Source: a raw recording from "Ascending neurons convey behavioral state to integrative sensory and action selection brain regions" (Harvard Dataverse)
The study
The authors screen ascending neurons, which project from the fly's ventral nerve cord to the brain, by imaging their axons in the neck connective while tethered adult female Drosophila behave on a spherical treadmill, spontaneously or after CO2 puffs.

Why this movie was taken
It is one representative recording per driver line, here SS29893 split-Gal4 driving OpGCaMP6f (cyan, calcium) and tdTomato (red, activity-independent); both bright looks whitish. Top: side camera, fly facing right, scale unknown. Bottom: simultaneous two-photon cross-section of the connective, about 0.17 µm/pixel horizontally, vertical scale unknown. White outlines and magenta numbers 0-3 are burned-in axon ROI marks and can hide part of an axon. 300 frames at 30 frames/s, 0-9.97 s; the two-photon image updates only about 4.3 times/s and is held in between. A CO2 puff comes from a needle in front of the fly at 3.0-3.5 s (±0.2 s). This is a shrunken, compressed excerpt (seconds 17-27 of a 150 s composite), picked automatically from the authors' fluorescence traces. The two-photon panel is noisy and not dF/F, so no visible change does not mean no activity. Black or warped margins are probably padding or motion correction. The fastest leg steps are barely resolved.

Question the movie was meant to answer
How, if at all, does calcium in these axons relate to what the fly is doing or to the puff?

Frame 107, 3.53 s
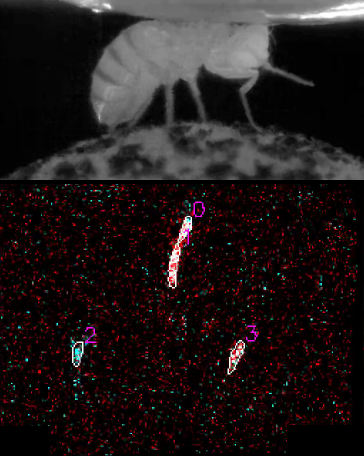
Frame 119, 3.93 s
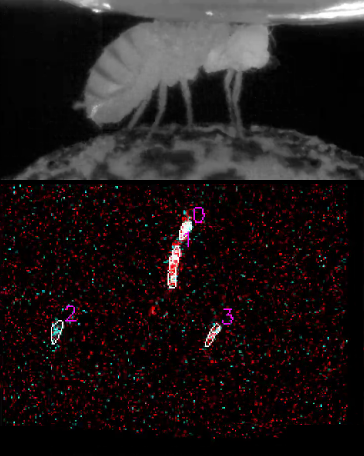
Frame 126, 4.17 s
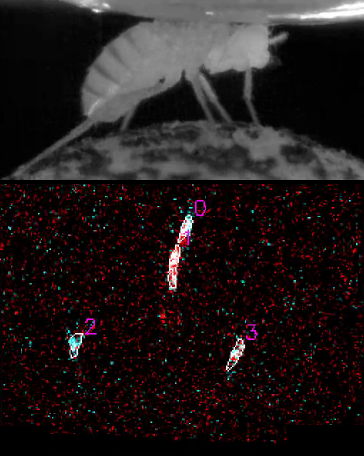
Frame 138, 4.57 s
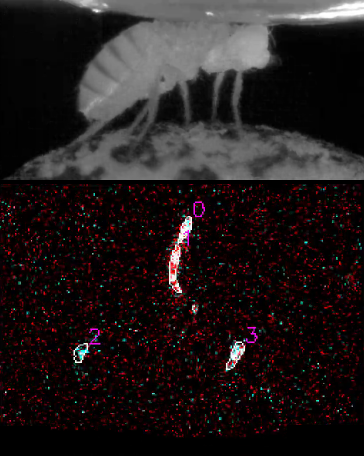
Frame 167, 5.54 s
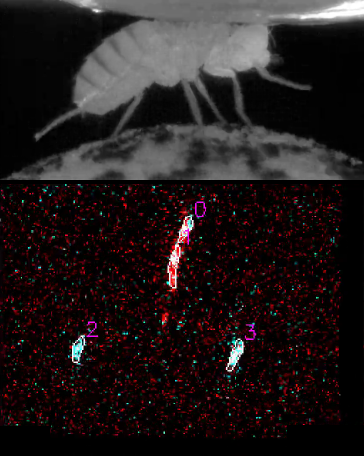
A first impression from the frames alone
Axons 2 and 3 are GCaMP-rich through sustained walking but not during equally vigorous rocking of the ball. Seen: neither axon is persistently GCaMP-rich while the fly rocks the ball at 0-1 s. Both are GCaMP-rich from about 4.8 to 7.4 s, through short stalls and long after the puff, and both are poorer in the final stand. Known: many ascending neurons report whole behaviours, and GCaMP6f smooths fast activity. Inference: the pair may report a walking state or the alternating step programme, not leg force or ball motion as such. A puff-induced arousal that outlasts the stimulus is the main rival, because the only long bout follows the puff.

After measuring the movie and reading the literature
Two axons bright in walking, dim in rocking
In one recording of one fly, two nerve-cord-to-brain axons were brighter during its one forward walk than during one episode of shaking the ball back and forth just as fast, but they did not switch on together: one lit up around an air puff and the other nearly two seconds later, well after the legs had started stepping.

First, what could not be tested: spontaneous walking, a second rocking episode, another SS29893 fly, or passive leg movement. This is one fly, one puff, one rocking episode and one forward walk; the cause is untested.

What the fly does. For 1.3 s it rocks the ball with mainly mid and hind legs, forelegs mostly planted. A rigid-sphere fit shows alternating yaw with almost no net rotation, yet the mean speed, 1.89 rad/s, is close to the 2.09 rad/s of the later walk. It then stalls with a curled abdomen, receives the puff at 3.0-3.5 s, turns strongly (-175 deg yaw, 4 deg forward, 3.0-4.2 s), walks forward (255 deg, 4.2-7.8 s), turns the other way (+85 deg, 7.8-8.4 s) and stands.

What the axons do. In 2 of 2 axons, all 11 images at 4.8-7.4 s are greener than all 6 rocking images, by green and by green/red ratio, with tdTomato much steadier. Against the final stand the separation is complete in green (11 vs 4 images) but not in ratio. ROIs 0 and 1 also rise, less, so the contrast is not exclusive to this pair.

What the first reader missed. Axon 2 crosses threshold at 3.0-3.2 s, axon 3 not until 4.87 s; during 3.5-4.8 s of stepping axon 3 looks as it did in rocking. The axon 2 minus axon 3 difference follows signed yaw (r about -0.6, absent in red), persists after the puff and is not improved by a puff term. But this was found post hoc on two large turns, is near zero during 0-3 s, and for axon 2 alone puff and yaw are equally good.

Explanation. I infer a drive linked to forward walking or stepping (60%), perhaps with a turn bias (40%). Forward rotation is only slightly better than total rotation (R2 0.64 vs 0.58 and 0.56). Axon 2's first rise comes with almost no forward rotation and axon 3's comes late, so a plain walking-state signal does not fit. Foreleg stepping cannot be separated from walking; it is the best single correlate of axon 2.

Could processing have produced it? The excerpt was picked from fluorescence traces, which guarantees a conspicuous change and hides what preceded the rocking; 4.3 Hz images, display contrast and compression limit timing to about 0.25 s and amplitude to relative terms. A steadier red channel and different onsets argue against a pure display or motion effect.

Nearest known: PMC10076225's walk and turn ANs and DNa01 axons. What is new is one within-trial rocking contrast; the paper's per-line figures, unavailable here, may already cover this line.

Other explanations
1) Foreleg stepping rather than walking state. For: foreleg motion energy is the best single correlate of axon 2 (r 0.86 at 0.8 s) and is low in rocking (5.5-5.8 vs 12-16 for most of the walk). Against: axon 3 is silent for over a second of vigorous foreleg motion. Not separable from walking here; about 40%, overlapping with the main explanation.
2) Puff-evoked arousal. For: the only long bout follows the puff; axon 2 starts within the puff; puff explains R2 0.18-0.22 of the left-right difference alone and 0.43 of ROI 1. Against: axon 3 flat for 1.4 s after the puff; both fall within about a second of stopping; puff alone R2 0.22 and 0.08. About 20% as main driver of 2 and 3; about 35% for axon 2's first rise.
3) Slow integration of any movement. For: total rotation R2 0.58 and 0.56 with long filters. Against: 1.3 s of equally fast rocking gives no rise, but the rocking is short and what preceded it is not in the excerpt. About 20%.
4) Tissue motion, focus or ROI misplacement. Axon 2 leaves its outline near 4.8 s, all four ROIs rise to some degree. Against: boxes larger than the ROI, steadier red, yaw relation absent in red. About 7%.
5) Display scaling or bleed-through. Against: axons 2 and 3 rise at different times and return to baseline. Under 5%.

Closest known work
Nearest: PMC10076225 (opened): walk ANs SS29579 synchronous with walking; turn ANs SS51046 both active in forward walking, with the left-right difference predicted by ball roll; such pairs asynchronous. Same: kind of encoding, preparation. Different: other line. What is left as new: one within-trial contrast of walking with equally fast rocking, in one fly.
PMC6197219 (opened): left and right DNa01 axons both linked to forward walking, each also to ipsilateral turning. Same logic; descending, not ascending.
PMC10168698 (opened): brain-wide activity rises in spontaneous and forced walk and needs the VNC connection; bears on proprioceptive origin, not on this cell.
PMC12222017 (opened): cites the source for walking and turning ANs; SS29893 not found in it.
PMC12778575, PMC12279373 (not opened, search result only): descending steering neurons.

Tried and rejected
One-dimensional phase correlation of the ball mixes yaw and forward rotation; replaced by a rigid-sphere fit checked with injected rotations. Green/red ratio per image is noisy for axon 2 (baseline SD 0.38), so green with a red control was the main measure; the ratio supports walk vs rock but not a clean walk vs final stand. Fixed boxes on other lines: SS46233 and SS36112 gave mostly parallel green and red changes, i.e. motion; in SS52147 both sides rose with puff and walking onset (left 24 to 37, right 27 to 33) with red rising too. SS36112, expected to be puff-responsive, gave no clean positive control, so the measure is validated only by changes visible in the main movie. Searches for SS29893 found nothing. Turn direction relative to the fly, and which image side is the fly's left, were not settled. That 2 and 3 are a left-right pair is assumed.

